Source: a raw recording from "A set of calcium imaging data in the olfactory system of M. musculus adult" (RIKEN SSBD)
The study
Two-photon GCaMP imaging in living adult mice of olfactory sensory neurons and of mitral/tufted (M/T) cells under controlled nasal airflow. Series vary airflow rate, odor, dilution, and periodic versus continuous airflow.

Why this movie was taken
It is one trial of many, not chosen for what it shows. It films the olfactory bulb, M/T cells (dendrites in glomeruli, inferred; GCaMP variant not recorded). Odor is valeraldehyde 1:100 (inferred from 'Val100'), with periodic airflow, one artificial sniff per 0.6 s (inferred). Odor onset at about 54 s is inferred from other trials of the series, not recorded; offset is not given. Both panels show the same 509 x 24 µm strip, 0.66 µm per pixel, enlarged 3x. Top: gray fluorescence, lightly smoothed. Bottom: dF/F against the mean of 47-52 s, 4 µm blur: black no change, red +30%, yellow +80%, white +150% or more, blue -25%, cyan -50%. The fixed scale can clip. There are 207 frames, 0.106 s apart, each the mean of 3 scans, covering 47.0-68.8 s of a 76 s recording. Motion, bleaching and detector offset are not corrected, so shifts of the narrow strip can mimic signal. Glomeruli are not labelled.

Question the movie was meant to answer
Does M/T calcium change with each artificial sniff and with the odor, where along the strip, in which direction, and with what timing?

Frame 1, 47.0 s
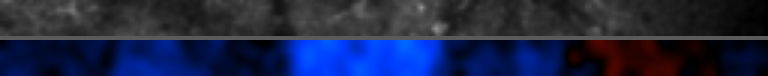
The filmed tissue is the glomerular layer of a living mouse's olfactory bulb, where mitral and tufted (M/T) cells probably contribute the GCaMP-labelled dendrites. Sensory neurons expressing the same odorant receptor converge on one glomerulus and release glutamate onto its M/T dendrites, while periglomerular and short-axon cells restrain both sides. Calcium entering during depolarization and spiking brightens GCaMP, so sister dendrites in a glomerulus tend to rise and fall together. Other work shows that many sensory neurons also respond to airflow pressure, so even odorless sniffs can drive the bulb. Here, pulsed airflow (probably every 0.6 s) is to be joined by valeraldehyde near 54 s, testing how odor input adds to that rhythm.

The network is now in its pre-odor state but is not uniform. A mid-strip stretch about 100 µm long, the size of a glomerulus, sits roughly 20–30% below its own 47–52 s mean, with sharp borders. Its dendrites are therefore probably in a calcium trough and must be higher at other baseline moments. Neighbors dip only weakly, and one stretch near the dim end is slightly raised. Such local, opposite deviations fit separate glomerular units better than a whole-strip shift, but one frame cannot show sniff-locking.

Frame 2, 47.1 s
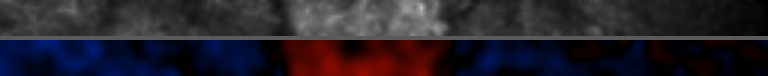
The mid-strip glomerulus has just switched from its calcium trough to a synchronous rise. Within one frame (about 0.1 s), its dendrites go from roughly 26% below their baseline mean to about 10% above it, a brightening of around 1.5-fold. The rise fills nearly the whole stretch and stops at the same sharp borders, while neighbors stay weakly below their means. This selectivity argues against a focus shift and supports the earlier reading of a single glomerular unit.

Such speed fits voltage-gated and NMDA-receptor calcium entry during a shared burst. A volley of sensory-axon glutamate, perhaps triggered by an airflow pulse, probably starts it. In other work, excitatory events are synchronized among cells of one glomerulus but not of different ones, and glutamate spilling over from external tufted cells helps excite mitral cells (rat slices) [PMC6709216]. The odor has not yet arrived, so valeraldehyde is an unlikely cause, but only repetition every 0.6 s would separate sniff-locking from a spontaneous burst. The slight elevation near the dim end has largely faded; one frame of it is too little to read.

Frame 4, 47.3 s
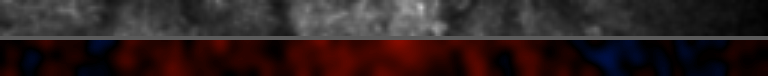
The mid-strip glomerulus has passed its calcium peak: its dendrites climb to roughly 20–25% above their mean at 47.2 s, then fall to about 10% above it by 47.3 s. Calcium entry has therefore probably slowed sharply within about 0.2 s of the rise, letting pumps and buffers clear it. A brief volley of sensory input, perhaps cut short by periglomerular inhibition, would explain this better than sustained firing.

The neighboring dendrites lag. On both sides they move from slightly below their means to slightly above, and they stay raised while the central glomerulus falls. These opposite directions argue against one common brightness or focus change. Weaker, later airflow input to those glomeruli is a likely cause, though spread through local circuits is possible. They end only about 5% above their means, so the lag needs repeating. Toward the dim end, dendrites stay near or just below their mean, showing no clear response.

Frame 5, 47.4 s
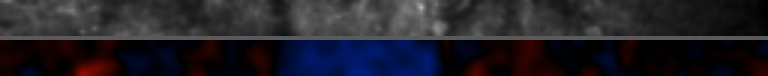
The mid-strip glomerulus is now emptying its dendrites of calcium: they fall together from roughly 10% above their baseline mean to about 8% below it in 0.1 s. The fall is steep and keeps the same sharp borders, so the glomerulus again behaves as one unit, although it is still well above its starting trough. Being below the mean need not imply inhibition, because that mean includes the peaks. So steep a drop does suggest that calcium entry has largely stopped and that extrusion and GCaMP unbinding are fast. Periglomerular inhibition may have helped end the burst.

The neighbors' small elevation has also mostly faded into patches near their means, leaving their apparent lag short and unproven. A patch less than 10 µm long, at the strip's edge toward the brighter end, rises to about 20% and cannot be told from noise in one frame. The whole excursion fits within 0.6 s, so sniff-locking predicts another rise near 47.7 s.

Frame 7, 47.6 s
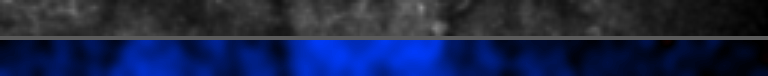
The mid-strip glomerulus has finished its calcium decay and now sits in a trough. Its dendrites drop from about 8% to 23% below their mean by 47.5 s, then barely change by 47.6 s, so the fast clearance phase is over and little new calcium is entering.

The neighbors follow later. A stretch about 40 µm wide on the brighter side falls to about 11%, then 14% below its mean while the center holds, and the dim-side flank sinks weakly. This supports a central lead, probably from earlier or stronger airflow drive, although a small focus shift could add to such a widespread dip. The isolated raised patch has vanished and was probably noise.

The central trough returns about 0.5–0.6 s after the first, as sniff-locking predicts, but one cycle cannot establish it.

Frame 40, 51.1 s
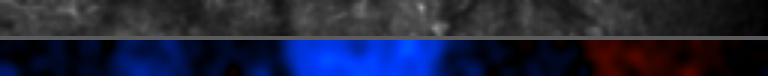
The mid-strip glomerulus has cycled without a miss. Its dendrites rise at 47.7, 48.3, 48.9, 49.5, 50.1 and 50.7 s, every 0.58–0.61 s, each time swinging from about -20 to -25% up to +20 to +27%. Repeated sensory volleys locked to the airflow now look more likely than spontaneous bursts, although the animal's own breathing could share this rhythm. The similar peaks suggest little adaptation before odor.

Neighboring glomeruli lag on every pulse, and by different amounts: the 40 µm stretch on the brighter side by about 0.06 s, the dim-side flank by 0.08 s and the brighter end by 0.13 s. A stretch toward the dim end, about 90 µm wide, is the latest, trailing by about 0.23 s, so it is slightly low at the central peak and about 5–10% up now. This explains its elevation at 47.0 s. Such graded delays fit later airflow input to each glomerulus better than two groups in strict opposition, though rebound from lateral inhibition is possible and the dim end's low brightness makes dF/F less secure.

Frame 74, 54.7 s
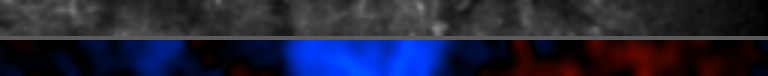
The mid-strip glomerulus is still following the pre-odor rhythm, with no detectable valeraldehyde response about 0.7 s after the inferred onset. Its dendrites leave a trough near -26% at 54.2 s, rise within one frame, peak around +25% at 54.4 s and are back near -23% by 54.7 s. No pulse since 51.1 s was missed, and this rise falls about 7.2 s after the first, or twelve 0.6 s periods, which strengthens airflow locking; independent breathing would have to hold that rate closely. The odor may not have reached the epithelium yet, or this glomerulus's receptor may bind it poorly.

The flanking dendrites lag again, up roughly 5–7% at 54.5 s as the center empties. The stretch toward the dim end repeats its long delay, about 5% low at the central peak and 5–10% up now, so its modulation is probably real. It starts sinking by 54.2 s, before the central rise, so later airflow drive explains it better than inhibition triggered by the center, although a slight strip-wide dip at that moment leaves this uncertain.

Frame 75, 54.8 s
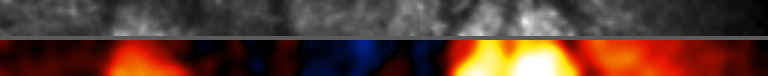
Valeraldehyde has now probably reached the bulb, recruiting glomeruli that barely followed the pre-odor airflow. Within one frame, dendrites in an 80 µm stretch just beyond the central glomerulus toward the dim end jump from near their mean to roughly 100% above it, clipping the scale in places. This stretch has two peaks, so it may hold two glomeruli. The stretch nearer the dim end gains about 30%, and locally 50%, and a separate patch on the brighter side, about 50 µm wide, gains about 35–50%. Such scattered gains, far above the earlier 5–10% modulation, fit receptor-specific sensory volleys driving M/T bursts better than a whole-strip shift.

The central glomerulus climbs only from about -23% to just below its mean. Its airflow-locked rise is due now, so this is probably that upstroke, caught early; weak odor binding or lateral inhibition cannot yet be judged. The 80 µm stretch, which trailed the center before odor, now starts first, as stronger drive reaching threshold sooner would predict. Onset about 0.8 s after the inferred odor time, on an expected pulse, suggests the odor arrived with this artificial sniff.

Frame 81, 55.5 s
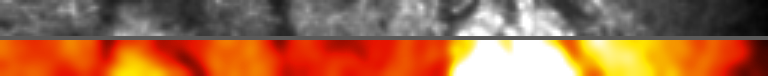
The odor-driven bulb now sorts into glomeruli with different timing, fitting a valeraldehyde volley that reaches different receptor types at different strengths. The 80 µm stretch clips the dF/F scale from 54.9 s on, but its raw fluorescence shows about 190% at 55.1 s, a sag to roughly 175% at 55.4 s and a refill to 195% at 55.5 s, so it already follows the sniffs while hardly emptying. The dim-end stretch climbs to about 85% by 55.1 s and only sags to 50% before the next pulse, so its calcium does not clear between sniffs either.

On the brighter side, the patch recruited first peaks by 55.1 s. Dendrites next to it, about 50 µm wide, follow, reaching roughly 100% at 55.2 s, and those at the brighter end peak near 80% at 55.2–55.3 s. Both are falling at 55.5 s while the early patch and the central glomerulus rise again. Weaker odor drive or slower circuit recruitment could delay them; these opposing directions argue against a whole-strip shift.

The central glomerulus keeps its 0.6 s cycle and similar swing, but peaks near +47% and troughs only near its mean. This added pedestal could be weak odor drive, residual calcium or scattered neuropil light, since the gaps also brighten.

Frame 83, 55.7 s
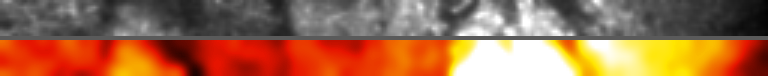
The odor-driven glomeruli are now in their second cycle, with activated sites in different phases of calcium entry and clearance. The central glomerulus climbs from about 35% to just over 50% at 55.6 s, then loses most of that gain by 55.7 s, keeping its airflow-locked timing.

The dim-end stretch rises alongside it, from roughly 70% to 90%, but then holds. This rise comes about 0.6 s after its first odor peak, so sniff-by-sniff sensory volleys probably refill dendrites that never emptied. Before odor it trailed the center by more than a third of a cycle, so valeraldehyde has probably advanced its effective drive, perhaps by pushing its axons to threshold sooner.

On the brighter side, the early patch sinks from about 55% to 47%, and its later neighbor from about 37% to 27%. The tissue between them falls close to baseline as both decline, so scattered light from these dendrites may contribute; it gives no clear evidence of inhibition. The 80 µm stretch is clipped in dF/F, but its raw fluorescence peaks near 200% at 55.6 s and slips to about 190%, so it too crests with this pulse.

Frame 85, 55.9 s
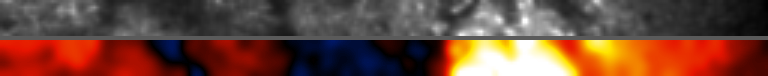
Most odor-driven glomeruli are now in the clearance phase of their second cycle, as sensory drive probably lapses between artificial sniffs and pumps outpace calcium entry. The central glomerulus empties fastest, from about 40% above its mean to 20%, then to just below the mean. This is lower than its first odor trough, so its pedestal has shrunk, but it is still above the pre-odor -25%, perhaps because it has not reached bottom.

The dim-end stretch falls from roughly 90% to 45%, except beside the 80 µm stretch, where it stays near 75%. The 80 µm stretch begins to leave the clipped range between its two peaks and at its edges, as its raw fluorescence drops from about 190% to 125%. That is far more than its sag in the first cycle, so both sites now clear much of their calcium between sniffs.

The early patch drops to about 15–20%, while the brighter end starts down a frame later, again lagging. A gap on that side dips below its mean, so lost scattered light or slight tissue motion may add to the fall; inhibition is not required.

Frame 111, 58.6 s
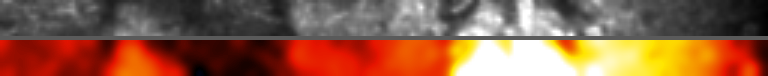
The odor response has settled from a broad onset burst into a sparser sniff-locked pattern. The bright-end dendrites, which first reached about 80%, now peak only near 20–25%, still after the center, and the early patch's later neighbor has dropped from about 100% to near 10% with little rhythm. The early patch keeps more of its response, swinging from near its mean to about 45% and starting up ahead of the center. Receptor adaptation, presynaptic inhibition or lateral inhibition could explain this selective loss; in other work, glutamate input adapts over successive inhalations in some glomeruli and persists in others [PMC8059884]. Bleaching fits poorly because other glomeruli stay strong.

The central glomerulus keeps a raised range, from troughs of about -8 to -13% to peaks near +35–44%, against -25% and +25% before odor, so a modest odor drive persists. Its 58.5 s upstroke comes nineteen 0.6 s periods after the first, further supporting airflow locking. The dim-end stretch cycles with it, between about 25–30% and 85%. The 80 µm stretch swings in raw fluorescence from about 95% to 180%, the largest sniff modulation in the strip, but its incomplete emptying suggests that sensory drive or slow calcium clearance bridges the pulses.

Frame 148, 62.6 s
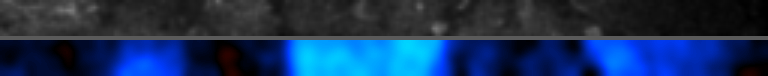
The bulb has left the odor-driven state and entered a post-odor low, so valeraldehyde drive probably ended after the pulse at 60.3 s. Until then sniffs still lifted the center to about +31–36%. The rise due at 60.9 s does not come: the 80 µm stretch drains steadily from about 170% through 50% at 60.9 s to its mean by 61.4 s, halving every 0.2 s or so, and the center falls through its old trough to -44%. Two round, cell-sized bodies, one at the 80 µm stretch's border and one near the strip's dim end, clear more slowly.

At 61.5 s the early patch and other flanks rise again by about 5–10%, but the center gains only about 5%. Airflow had therefore probably resumed, or never stopped, while the center could barely answer. Its next rise, at 62.1 s, keeps the original phase, twenty-five 0.6 s periods after the first, yet reaches only -29%, about its pre-odor trough.

The dim-end stretch stays about 20% low with little rhythm, while the strongest odor responder is back near its mean, so undershoot does not scale with odor response. Lost airflow drive through adapted sensory neurons or depressed release could explain it, or lingering inhibition; elsewhere, suppressed M/T calcium usually accompanied reduced glutamate [PMC8059884]. Uniform bleaching or a focus shift fits poorly, because the bright end remains near its mean with unchanged structure.

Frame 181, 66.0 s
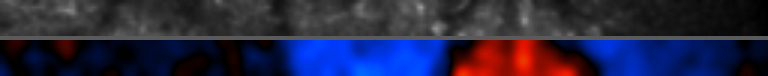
The bulb is recovering from its post-odor low, but each glomerulus is taking its own course. The central glomerulus climbs pulse by pulse, its peaks going from -11% at 62.8 s through about 0% at 64.1 s to +10% now, from a trough near -30%. It has regained most of its pre-odor range, and its 65.7 s upstroke falls thirty-one 0.6 s periods after the first, so airflow locking has survived the odor. Sensory release and M/T drive have probably recovered from adaptation or depression.

The 80 µm stretch does not simply return to its starting state. Its pulses grow in step with the central recovery, from about +2% at 62.9 s to +19% at 64.2 s and +35% by 65.3 s, against about +5% before odor, while its troughs return to its mean. It peaks about 0.2 s after the center. Because calcium empties fully between pulses, a stronger or longer volley per sniff fits better than tonic drive; residual valeraldehyde, rebound from inhibition or lasting synaptic sensitization could supply it.

The early patch, previously depressed, reaches about +15–20%, then returns near its mean. The dim-end stretch, also odor-excited, stays about 10–18% low with only a weak rhythm. These contrasting neighbors fit glomerulus-specific aftereffects better than bleaching or a whole-strip focus shift.

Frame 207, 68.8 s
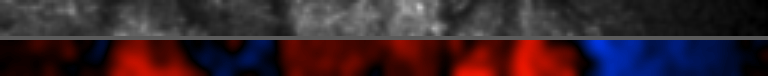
The bulb has settled back into airflow-driven cycling, but with an altered balance among glomeruli. The central glomerulus again swings from about -30% to +8–12%. Its dendrites refill within one frame at 68.7 s, thirty-six 0.6 s periods after the first rise, so its airflow-locked drive keeps its phase through the odor, at slightly reduced strength.

The 80 µm stretch keeps its stronger rhythm, steady since 65.3 s: it peaks near +26–33% while the center empties and falls to within a few percent of its mean before each pulse. It trails the center by about 0.14 s, against 0.08 s before odor. Its pulse-evoked calcium entry therefore remains larger and later than before odor, with no sign of fading over the last five or six sniffs, which argues against a quickly clearing odor residue.

The early patch starts up with the center but is still climbing at 68.8 s, so its lead during odor has gone. The dim-end stretch stays about 8–16% low, recovering slowly, and now carries a small rhythm timed with the 80 µm stretch and strongest next to it, so scattered light from that neighbor may contribute. Persistent local inhibition or depressed sensory release could hold it down, though its low brightness leaves bleaching open.

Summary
Each olfactory bulb glomerulus combines sensory-axon glutamate with local inhibition and behaves here as a unit with its own gain and phase. Before odor (47.0-54.7 s), a central, 100 µm glomerulus cycles every 0.60 s without a miss, from about -25% to +25%, with one-frame upstrokes. Flanking dendrites follow weakly and later, and a dim-end stretch is latest.

At 54.8 s, probably as valeraldehyde arrives, the 80 µm stretch beside the center jumps about 100% in one frame and soon reaches nearly 200%. The dim-end stretch and an early patch on the brighter side join, and brighter-end dendrites follow in one large transient that soon shrinks. The 80 µm stretch keeps cycling, between about 90 and 180%, while the center rides on a modestly raised range.

After the pulse at 60.3 s, the next rise is missing. The 80 µm stretch drains to its mean by 61.4 s and the center falls to -44%, hardly answering the pulse at 61.5 s although its flanks do. The center recovers pulse by pulse by about 66 s. Over the same sniffs the 80 µm stretch's small rhythm grows to several times its pre-odor size, while the dim-end stretch stays depressed.

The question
Largely answered for this trial. M/T calcium rises and falls at the artificial-sniff period: central upstrokes at 47.1, 50.7, 54.3, 58.5, 62.1, 65.7 and 68.7 s all fit multiples of one 0.6 s clock, and every pulse between is present except around odor offset (60.9 s, and nearly 61.5 s). Before odor the center leads the brighter-side patch by about 0.06 s, the 80 µm stretch by 0.08 s, the brighter end by 0.13 s and the dim end by 0.23 s. During odor these lags nearly vanish in the 80 µm and dim-end stretches, and the patch starts slightly ahead. Odor increases calcium from 54.8 s, most in the 80 µm stretch, then the dim-end stretch and brighter-side sites; the center gains only modestly. Decreases appear afterward, from about 60.9 s, deepest in the center, then the dim-end stretch and early patch.

Without an airflow or breathing record, locking to the artificial sniff is likely but unproven, and odor latency is inferred. The dF/F scale clips the largest response, though raw fluorescence recovers its size. The tissue hardly shifts sideways, so motion within the plane explains little; focus is unchecked, and one trial cannot establish reproducibility.

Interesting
1. The 80 µm stretch returns to its mean and a small rhythm, then over about 4 s its sniff response grows from roughly +5% to +30-35%, peaks later than before odor, and stays. Growth after emptying fits poorly with simple odor washout; it parallels the center's recovery, so sensory adaptation lifting, followed by synaptic sensitization or release from inhibition, is possible. The gain is clear, its cause uncertain. Blank-air trials and imaging sensory axons alongside M/T dendrites would locate it.

2. The central glomerulus, weakly odor-driven, loses its airflow response at odor offset, while the strongest responder only returns to its mean. Cross-adapted airflow drive or lateral inhibition could explain this; in earlier work suppressed M/T calcium mostly accompanied reduced glutamate [PMC8059884], which favors lost input. The low is clear; the missing 60.9 s pulse could also be an interrupted airflow. An airflow record, and glutamate imaging, would test it.

3. The dim-end stretch trails the center by more than a third of a cycle before odor, moves with it during odor, then stays low. Odor may bring sensory axons to threshold earlier, then leave release depressed. Confidence is low because the tissue is dim and its weak rhythms may include light from its neighbor. Varying airflow rate, with repeats, would test the phase shift.

